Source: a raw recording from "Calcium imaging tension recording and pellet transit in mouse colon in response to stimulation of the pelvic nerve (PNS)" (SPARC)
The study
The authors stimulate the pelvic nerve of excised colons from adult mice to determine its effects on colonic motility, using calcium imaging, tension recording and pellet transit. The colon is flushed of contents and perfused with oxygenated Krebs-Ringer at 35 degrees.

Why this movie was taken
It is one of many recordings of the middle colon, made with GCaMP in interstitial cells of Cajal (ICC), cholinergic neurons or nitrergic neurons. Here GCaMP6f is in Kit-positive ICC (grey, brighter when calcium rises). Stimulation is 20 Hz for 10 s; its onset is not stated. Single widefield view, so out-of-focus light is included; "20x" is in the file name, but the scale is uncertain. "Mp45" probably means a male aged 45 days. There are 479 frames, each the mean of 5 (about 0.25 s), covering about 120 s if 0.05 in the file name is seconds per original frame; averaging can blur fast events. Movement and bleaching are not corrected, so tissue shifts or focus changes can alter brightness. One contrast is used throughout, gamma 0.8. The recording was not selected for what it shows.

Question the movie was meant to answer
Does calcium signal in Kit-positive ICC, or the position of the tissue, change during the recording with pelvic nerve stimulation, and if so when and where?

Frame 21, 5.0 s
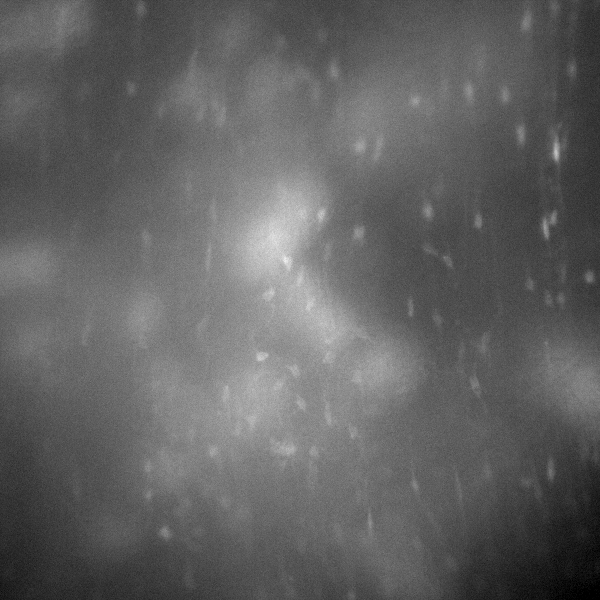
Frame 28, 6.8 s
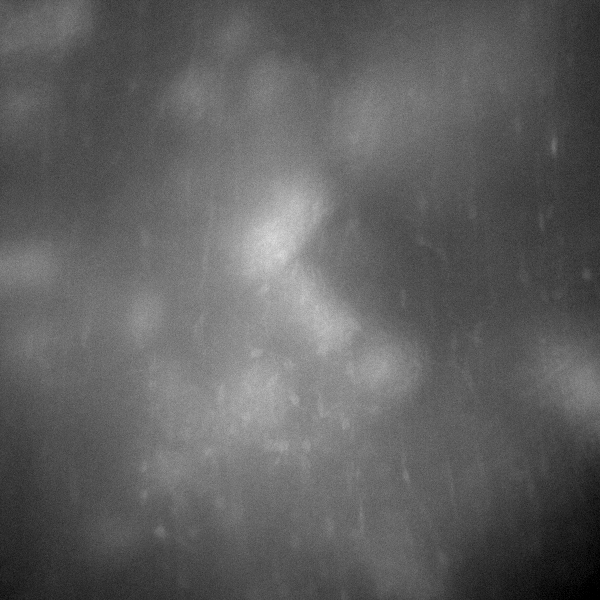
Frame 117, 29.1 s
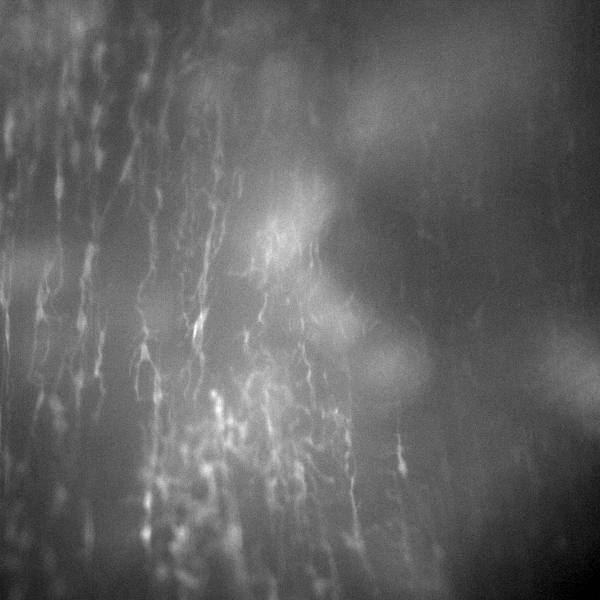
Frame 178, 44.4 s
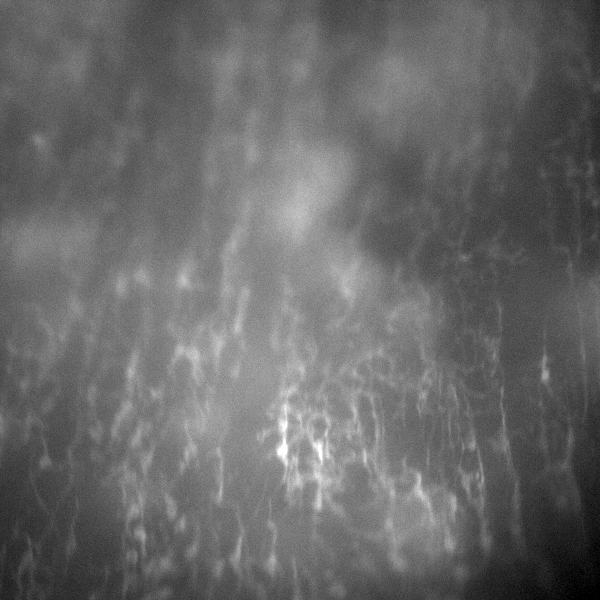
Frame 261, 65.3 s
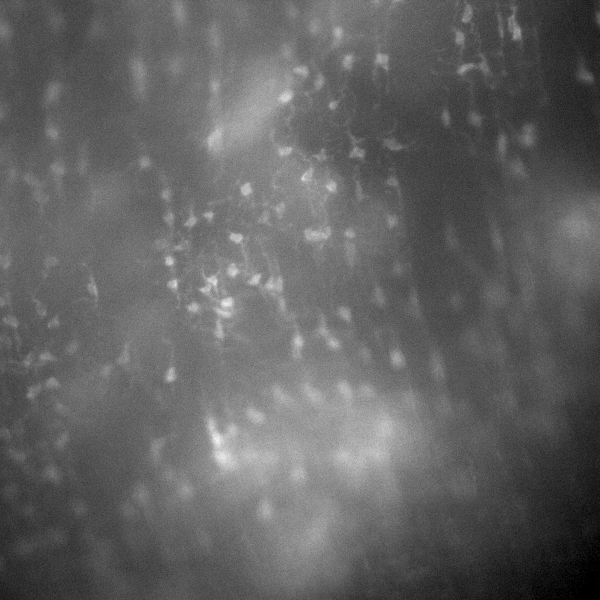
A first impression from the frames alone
The wall moves about 3 s before the next ICC wave, while the visible ICC are almost silent. At 34.1 s only a few fading cell bodies remain lit near the late-recruited side, yet the field slides sideways, reverses and goes on to its largest excursion. The next local wave starts at about 36.9 s. The order is opposite to the early cycles, where movement followed calcium. Visible ICC therefore did not initiate this movement; neurogenic contraction, the perpendicular muscle layer or a pull from contracting colon outside the field could. Timing would fit a pelvic stimulus near 30 s, but the onset is not given.

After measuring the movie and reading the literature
Gut wall moves before its pacemaker cells fire
In one event in one recording, about four seconds after the probable start of pelvic nerve stimulation, a motionless piece of mouse colon began to slide two to three seconds before its visible pacemaker cells fired their next calcium wave, which fits the nerve-evoked contraction that what appears to be the same group has already described.

The tests that would settle cause could not be run: there is no stimulus log for this file, no unstimulated movie, no nerve blocker and no wider view. What follows is one event in one recording.

Interstitial cells of Cajal (ICC) pace the small contractions of the colon; their calcium normally rises 180 ms before the wall moves (PMC7806270). Here that order is reversed once. After the fourth ICC wave the tissue was almost motionless. At frame 137 (34.07 s) it began to slide left, then up from 36.1 s, while ICC signal was at its floor. The first ICC lit at the left edge at 36.3 s and the field at 37.07 s, a lead of 2.2-3.0 s. The largest movement, about 80 px to the right, came after ICC onset. The start at frame 137 and its leftward direction appear in 15 of 15 analyses across filter scales and regions. The size is less certain: 7-10 px for the whole field, but 4.5-34 px by region, with fading cells probably confounding one quadrant. Local ICC brightening was no greater than in the three earlier gaps, though not zero. Abrupt starts are unique only under strict thresholds, and movement in quiet gaps is common after 41 s.

The stimulus time is inferred. What appears to be the same group's paper (PMC11937701) gives pelvic nerve stimulation 30 s into each 2-minute video. In one of two cholinergic movies neurons light up at 30.6-30.8 s, over 2 s before fast movement; the other shows no clear step. The largest displacement falls at 30-46 s in 4 of 5 other movies, a window chosen after looking; the fifth does not stand out. The paper already reports nerve-evoked contraction with neurons responding before movement, and a small movement before the larger one in spontaneous contractions. Onset of that evoked contraction is the simplest account. The leftward first step differs from its rightward example.

The reader's interpretation is partly supported: visible ICC did not lead the first movement. An ICC wave outside the field is not excluded, since waves enter from the left, although 3 of 3 earlier gaps showed no such start. ICC in other layers could be missed. Averaging five frames limits timing to 0.25 s but cannot produce a 2-3 s lead. None of the 3 other ICC movies could test the claim because of blur.

Wave 4 also lacked the jerk that followed waves 1-3; most later waves lack it too, so early inhibition is only a lead.

What remains new is small: ICC timing at the likely onset of pelvic stimulation, not described in the passages I read.

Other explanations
1. Passive pull from nerve-evoked contraction outside the field (a form of the best explanation; about 50% that it explains step 1). For: PNS gives a distal pre-contraction. Against: tissue does not shift rigidly across scales and quadrants; unlabelled local longitudinal muscle is possible. Strain maps unreliable.
2. An ICC wave outside the field caused it (about 15%). For: waves enter from the left at 230-430 px/s, so one 2 s away would be 460-860 px outside, and step 1 is toward that side. Against: 3 of 3 earlier gaps with the same entry side had at most 1 px/frame. Not excluded.
3. Spontaneous neurogenic contraction by coincidence (about 6%). For: one about every 5 min; no unstimulated control. Against: 4 of 5 other movies have their maximum in the same window.
4. Delayed mechanical relaxation after wave 4 (about 4%). Against: over 1 s of near-stillness first.
5. Artefact (about 2%). Each frame is the mean of 5 (0.25 s), so timing is good only to one frame and very brief ICC events may be diluted; this cannot create a 2-3 s lead or a slide. Widefield projection may hide ICC in other layers and mix layers in the motion track. Fading ICC inflate one quadrant. The excerpt keeps every frame; no duplicates.
6. ICC active but unseen, which challenges silence only (about 10%). Background stays sharp and faint processes remain visible in frames 140-144.

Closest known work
NEAREST: PMC11937701 (opened, several passages). Same preparation and stimulus; PNS evokes a neurogenic contraction with cholinergic responses before movement, and spontaneous neurogenic contractions can start with a small movement. What is left as new: one event in which local ICC calcium at likely PNS onset lags the first movement by 2-3 s; not described in the passages I read.
PMC7806270 (opened, passages): colonic submucosal ICC calcium leads displacement by 180 ± 15 ms in spontaneous activity; here the order is reversed once.
PMC6416298 (opened with a word search that matched nothing; otherwise abstract opening): nitrergic suppression of ICC in proximal colon.
PMC9837477 (not opened; search opening only): sympathetic nerve stimulation and neurogenic motor activity in guinea pig colon.

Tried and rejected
First phase-correlation script failed, replaced by cross-correlation. Tile strain maps rejected as unreliable. Low ICC signal in other ICC movies rejected as evidence of silence because of blur and defocus. Onset of movement in those movies rejected because they already move before 30 s. 'Only abrupt start in the movie' narrowed after a threshold sweep. 'All five other movies' narrowed to 4 of 5. A claim of complete ICC silence narrowed to 'no more than in earlier quiet gaps'. One literature search for pelvic-nerve inhibition of phasic contraction found nothing close.

